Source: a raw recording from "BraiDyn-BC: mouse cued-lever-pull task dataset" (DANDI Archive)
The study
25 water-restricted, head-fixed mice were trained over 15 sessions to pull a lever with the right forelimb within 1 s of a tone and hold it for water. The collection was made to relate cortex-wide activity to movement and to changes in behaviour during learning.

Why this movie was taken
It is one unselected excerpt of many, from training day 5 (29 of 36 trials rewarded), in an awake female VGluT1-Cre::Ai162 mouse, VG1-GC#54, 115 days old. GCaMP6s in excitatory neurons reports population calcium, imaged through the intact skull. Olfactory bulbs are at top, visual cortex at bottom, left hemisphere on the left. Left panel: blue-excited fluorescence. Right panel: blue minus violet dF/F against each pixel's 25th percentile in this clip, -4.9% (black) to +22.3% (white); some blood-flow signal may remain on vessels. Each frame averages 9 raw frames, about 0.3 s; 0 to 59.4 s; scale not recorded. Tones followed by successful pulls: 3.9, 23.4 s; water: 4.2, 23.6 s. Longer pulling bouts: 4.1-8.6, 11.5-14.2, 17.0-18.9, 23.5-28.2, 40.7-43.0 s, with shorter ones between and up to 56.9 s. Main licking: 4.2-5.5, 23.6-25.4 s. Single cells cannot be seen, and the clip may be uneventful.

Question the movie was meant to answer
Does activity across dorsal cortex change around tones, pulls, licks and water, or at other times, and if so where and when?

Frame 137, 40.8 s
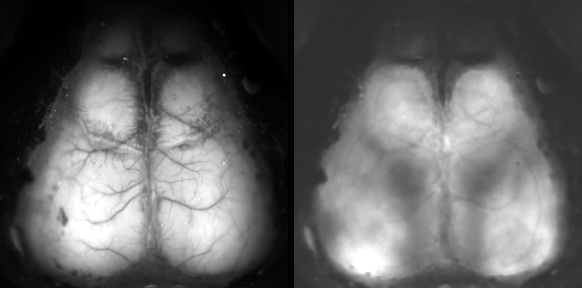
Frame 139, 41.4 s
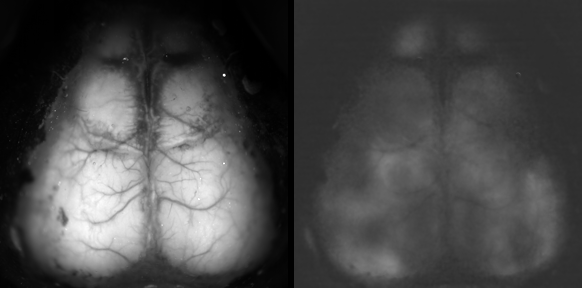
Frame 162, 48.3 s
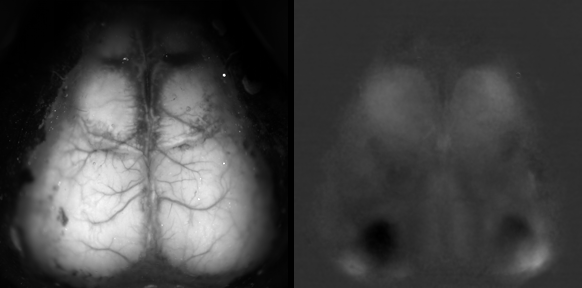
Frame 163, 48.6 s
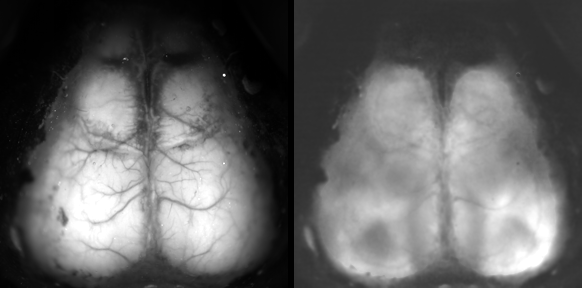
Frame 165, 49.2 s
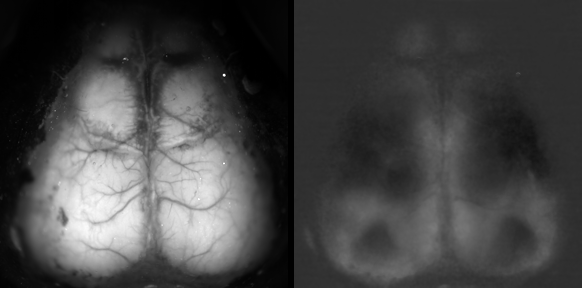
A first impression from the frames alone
A round visual-cortex zone stays a trough before, during and after a cortex-wide surge. Seen: at 48.3 s a sharply bordered round zone is silent in left visual cortex, with a weaker partner on the right. At 48.6 s almost all cortex jumps, and both zones rise but stay troughs. At 49.2 s they are still there. Probable pockets at similar sites appear at 9.9-10.8 s (right), 35.4 s (both) and 40.5 s (left). Known: neighbouring parts of V1 represent different parts of visual space and get separate thalamic input. Inference: a retinotopic part of V1 loses drive or is inhibited independently of the surrounding V1 and higher areas. The zone is smaller than the wedge that falls at 20.1-20.7 s, so part of V1 may switch off separately from the rest.

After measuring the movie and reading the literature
Dim visual-cortex patch persists through a brain-wide surge
In one event in one mouse working in darkness, a round patch in probable visual cortex on each side rose with a cortex-wide burst of activity but stayed about 4-5 percentage points dimmer than its surroundings for roughly a second.

Mouse visual cortex is often averaged as one region. In this excerpt a round zone in probable V1, with a partner on the other side, stayed dimmer than its surround through a cortex-wide rise. The deficit was 4.1 to 4.6 points of dF/F on the left and 3.4 to 4.0 on the right over frames 162-164, and nearly gone by 166. It is closed on all sides at frames 162-165. Blue fluorescence shows it without violet correction; only left blue at frame 163 is saturated and excluded.

The counts limit the claim. Troughs carried through surges are 1 of 10 here and 0 of 20 in two other movies of this mouse. Closed pockets occur somewhere in lateral posterior cortex in 3 of 5 other movies, and in 1 of 3 other mice. With this event removed, 9 of 13 left trough episodes fall at the same site, but on the right 3 of 13 is chance and at rest none of 6 do. Bright peaks also favour the left site. So a fixed silent zone is not established.

The zone was not silent in the surge. It rose 13.6 points against 14.7 around it on the left and 16.4 against 17.5 on the right. It was already low one frame earlier, when blue rose 1.0 against 2.4; the corrected left value at 161 is clipped. Against a purely additive reading, the core normally changes 1.14 times as much as the ring, so it may have been held back somewhat. Per-pixel baselines matter too: in raw units the core rose more than the ring.

Could processing create it? Averaging nine raw frames hides any lag under 0.3 s, and clipping and baseline choice affect sizes, but neither makes a round zone below baseline in a brightening field. The 60-s excerpt makes rarity and site statistics weak.

I favour local, partly bilateral ongoing activity carried by a global event (0.60). Inhibition or lost drive (0.22) is untested, and excitatory population calcium cannot separate the two. Eye or light effects (0.12) are untested without eye video, though recording was in darkness with shielded eyes; contrast does correlate with movement.

The source passages read treat VISp as one trace. The nearest opened paper, PMC6510533, reports local bilateral fluctuations that add to visual responses. What is left as new is a single sub-V1 example. Retinotopic mapping and gaze across full sessions would decide whether it has a fixed identity.

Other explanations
1. Local inhibition or lost drive in part of V1 (first reader), 0.22. Seen for: blue core rose +1.0 vs +2.4 at 162 and core rose less than its usual 1.14 times ring at 163. Against: it still rose 13.6 points and refilled by 166. Deciding test, interneuron or thalamic recording, cannot be run here.
2. Eye or light effect (blink, gaze, 910-nm LED, stray light), 0.12. For: bilateral; contrast correlates with load (left 0.32, p 0.033; right 0.49, p <0.01) and with pulling (0.25, p 0.011; 0.33, p <0.01). Against: darkness and eye shielding; no consistent trough at pull onset (values -4.7 to +2.4). Eye video not available here.
3. Blood flow, vessel or correction, 0.03. Against: blue alone shows it, violet estimate opposite in sign (left 163 excluded); no matching vessel by eye.
4. Processing artefact, 0.03. Clipping exaggerates uncertainty at 161; per-pixel 25th-percentile baseline (core 27% brighter left, 24% right) affects rise ratios. Neither makes a sub-baseline round zone at 162 next to brightening cortex.

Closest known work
Nearest: PMC6510533 (opened at passages). Same: widefield mouse cortex, bilateral ongoing fluctuations local to areas, adding to other activity. Differs: adds to visual responses, by area; monocular V1 less bilateral. Left as new: a round sub-V1 deficit carried through a movement-related surge in darkness, one event.
PMC7179949 (opened at passages): several components within one V1 region; method, no quiet zone in passages read.
PMC5883328 (opened at passages): arousal affects V1 and LM differently; between areas, voltage.
PMC5030095 (opened at passages): V1 excitatory cells largely unresponsive to running in darkness; cellular.
PMC5550430 (opened at passages): drug-induced focal V1 increases with homotopic foci.
PMC9534749, PMC10506534: not opened, abstracts only; saccade signals in mouse V1.

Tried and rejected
Blood-flow origin. Protection from the surge: rejected, core rise 93-94% of ring. General exclusion of the core from surges: rejected, core rises less than ring in only 4 of 10 left and 2 of 10 right here, 2 of 15 and 0 of 15 at rest, 0 of 5 and 0 of 5 on day 12. Trough-only zone: rejected. Fixed site on the right or at rest: not supported. Consistent pull-onset trough: not found. Same-site pockets at 10.5-10.8 and 40.5 s: not found. My first draft's 10 of 14 count included the defining event; now 9 of 13. Its use of left blue at 163 is withdrawn (saturation), as is its claim that nothing similar occurred at a posterior rise elsewhere (rec_16131037 frames 130-131).

